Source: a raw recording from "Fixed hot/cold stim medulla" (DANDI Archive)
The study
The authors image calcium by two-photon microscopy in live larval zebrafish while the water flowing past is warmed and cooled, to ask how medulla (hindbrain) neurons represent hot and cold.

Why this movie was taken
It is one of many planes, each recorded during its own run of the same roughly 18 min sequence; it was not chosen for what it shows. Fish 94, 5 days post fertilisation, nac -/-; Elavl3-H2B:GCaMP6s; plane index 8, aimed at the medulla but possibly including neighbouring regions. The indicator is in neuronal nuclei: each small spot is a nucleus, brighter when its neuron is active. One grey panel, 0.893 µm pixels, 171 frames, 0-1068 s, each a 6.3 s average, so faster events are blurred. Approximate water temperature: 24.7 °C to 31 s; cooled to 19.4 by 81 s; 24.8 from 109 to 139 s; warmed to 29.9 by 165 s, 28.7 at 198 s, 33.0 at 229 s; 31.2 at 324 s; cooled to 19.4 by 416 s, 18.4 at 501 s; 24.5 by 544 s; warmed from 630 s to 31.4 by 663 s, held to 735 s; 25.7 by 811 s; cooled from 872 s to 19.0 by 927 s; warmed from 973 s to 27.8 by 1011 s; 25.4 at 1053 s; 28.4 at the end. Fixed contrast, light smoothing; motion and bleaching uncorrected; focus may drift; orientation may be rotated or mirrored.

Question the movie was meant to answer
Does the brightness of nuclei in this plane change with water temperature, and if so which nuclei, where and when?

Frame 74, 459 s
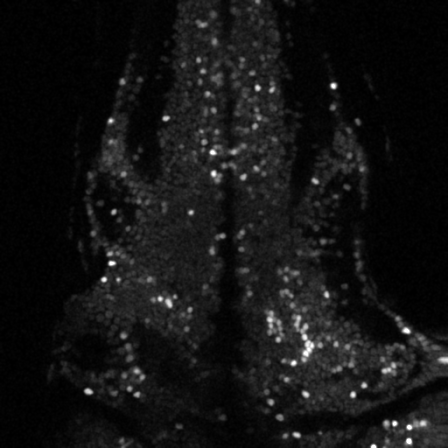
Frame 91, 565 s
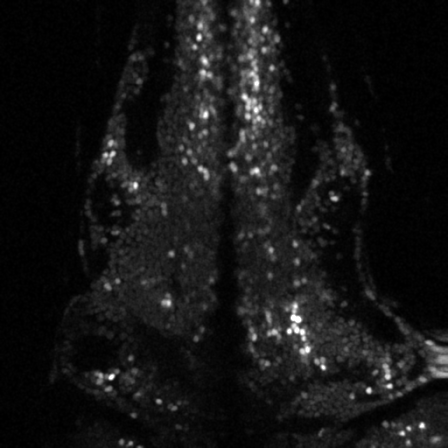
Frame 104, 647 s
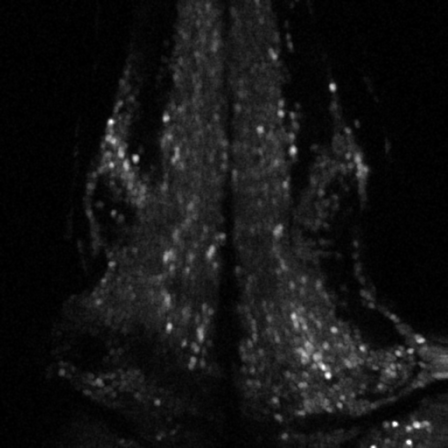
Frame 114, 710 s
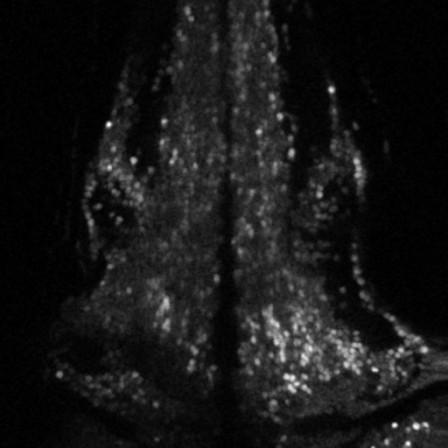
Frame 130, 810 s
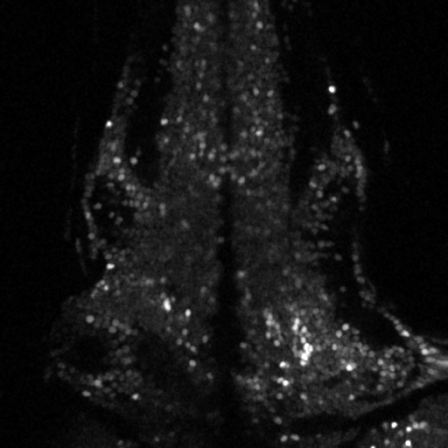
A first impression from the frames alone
A peripheral edge cell that is bright in both long colds and faint after rewarming. Seen: one nucleus in the edge strand stands out from its neighbours at 452-515 s and again, at nearly the same place, at 880-980 s. It outlasts the fading lateral hindbrain neurons at 484-515 s, and is faint or absent at 547-565 s and 1005 s. The notes treat this strand only as a focus landmark. Established: a nuclear rise in H2B:GCaMP6s reports sustained calcium, and how fish sense cold is unresolved. Inference: if this is a cranial sensory or skin-associated neuron, it may carry a tonic cold signal into a hindbrain that adapts. Against this, it is already bright at 880 s, only 8 s after cooling begins, and the long colds share similar layers that differ from the rewarmed ones. Its identity is unknown.

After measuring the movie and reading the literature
Edge nucleus dims when focus shifts, not cold-tuned
A bright nucleus at the edge of the larval fish hindbrain looked cold-specific, but it is just as bright in hot water and dims after rewarming, probably because the imaged layer shifts.

The decisive test, measuring this nucleus's depth in a z-stack or with an activity-independent label, cannot be run on these files. The cause below is therefore inferred.

The claim was that one nucleus in the strand beside the hindbrain is bright in both long colds and faint after rewarming, perhaps a peripheral neuron carrying a steady cold signal into a brain that adapts.

Seen: the nucleus is real, and it sits at the tip of the right strand. It is bright in 2 of 2 long colds and dim in 3 of 3 periods after rewarming. But it is as bright in 2 of 2 hot holds, and bright in 2 of 2 neutral periods that do not follow cold. Cold selectivity therefore fails in this one cell, in one fish. A contrast that picks up 122 cold-selective spots gives this nucleus equal values in cold and heat.

Inferred: depth best explains the dimming. With the strand left out, the rewarmed periods form one distinct image state with abrupt edges, nearer plane 5 and farther from plane 13. At 24-26 C, brightness ranges from 29 to 239 and follows the depth index (r=0.83 in 44 frames). A stricter measure from dim, inactive texture gives -0.85 with similarity to the first rewarmed layer in 37 neutral frames. In one well-matched band, 9 cold, 4 neutral and 2 hot frames overlap. Near the end the nucleus brightens almost fourfold in one frame as the tissue in view changes.

Against this reading: where the layer is most like the rewarmed one, cold frames are brighter than neutral ones (4 against 7 in one band, 6 against 24 in the top quartile), and 3 against 9 on the plane index. At 1000-1028 s it is far dimmer than its texture state predicts. Only 4 of 28 strand nuclei behave this way. Fixed landmarks did not work as a focus gauge, and a neighbouring-plane strand cell is dimmer in heat. The axial-motion paper I opened says cell bodies change little with shifts of a few microns. A brief silencing after rewarming thus remains possible.

Identity is open: in plane 5 the strand joins the lateral brain, so a place outside the brain is not secure. The record says nothing about this cell and no source paper was found. The single uncorrected optical section could itself produce the result. The cold-sensor reading is not supported; a focus artefact is most likely.

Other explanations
1. Tonic cold sensor feeding an adapting hindbrain (about 3%). For: bright in 2 of 2 long colds. Against: equally bright in 2 of 2 hot holds and 2 of 2 neutral periods not preceded by cold.
2. Neuron active in most states and silenced for a while after rewarming from cold (about 12%). For: dim in 3 of 3 rewarmings; cold above neutral in the least well matched bins; 1000-1028 s is dimmer than its image state predicts. Against: the layer changes in the same 3 periods, and recovery takes one frame with a layer jump.
3. Different nuclei in the two colds (about 3%). For: several bright nuclei line the strand in plane 13. Against: tracked position moves only a few pixels.
4. Another edge nucleus was meant (about 2%): x=357, y=120 gives 41/48 in cold, 18/21 hot, but 38 at neutral; x=93, y=233 gives 61/113 cold, 21/18 hot, a real but fainter cold-selective candidate on the other side, not followed.
5. Noise or bleaching: rejected, since it falls and returns three times.

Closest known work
PMC7318612, the nearest paper opened (by keyword): z-motion changes the intensity of regions as they go in or out of focus, and it corrects this with a reference stack. Same: brightness changed by axial shift. Different: mouse synaptic imaging during behaviour; it states that somata of about 10 µm change relatively little when displaced a few microns, which weakens the analogy unless the shift here is comparable with a nucleus. What is left as new: nothing biological, only this instance in a temperature protocol.
PMC9408333, not opened (abstract): gluk2 knockout zebrafish and peripheral cold sensing as background.
PMC5492152, not opened (abstract): cold coding by mouse skin fibres.
No paper on a cold-tonic cell in this strand was found in these searches.

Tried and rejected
Left-strand nucleus near x=110, y=121: also bright in heat and low after rewarming, so not cold-specific. Whole-field landmarks (right-edge triangle, skin line) did not follow the depth index (|r| up to 0.3): a failed attempt at an independent focus gauge, and it counts against certainty. Plane 13 cell at x=333, y=114: bright in cold (247, 188) and neutral (168-244) but lower in heat (135, 120; r=-0.50), so it supports bright nuclei there but not a temperature-independent one. A script error in a check was fixed in 21, and one in a check in 36. Averaging: each frame is a 6.3 s mean of 15 raw frames with no motion correction; it cannot create the minutes-long dimming but blurs fast shifts and could mix layers within jump frames. A single optical section is exactly what lets an axial shift look like a change of activity. Fixed contrast and clipping hide differences among bright frames.

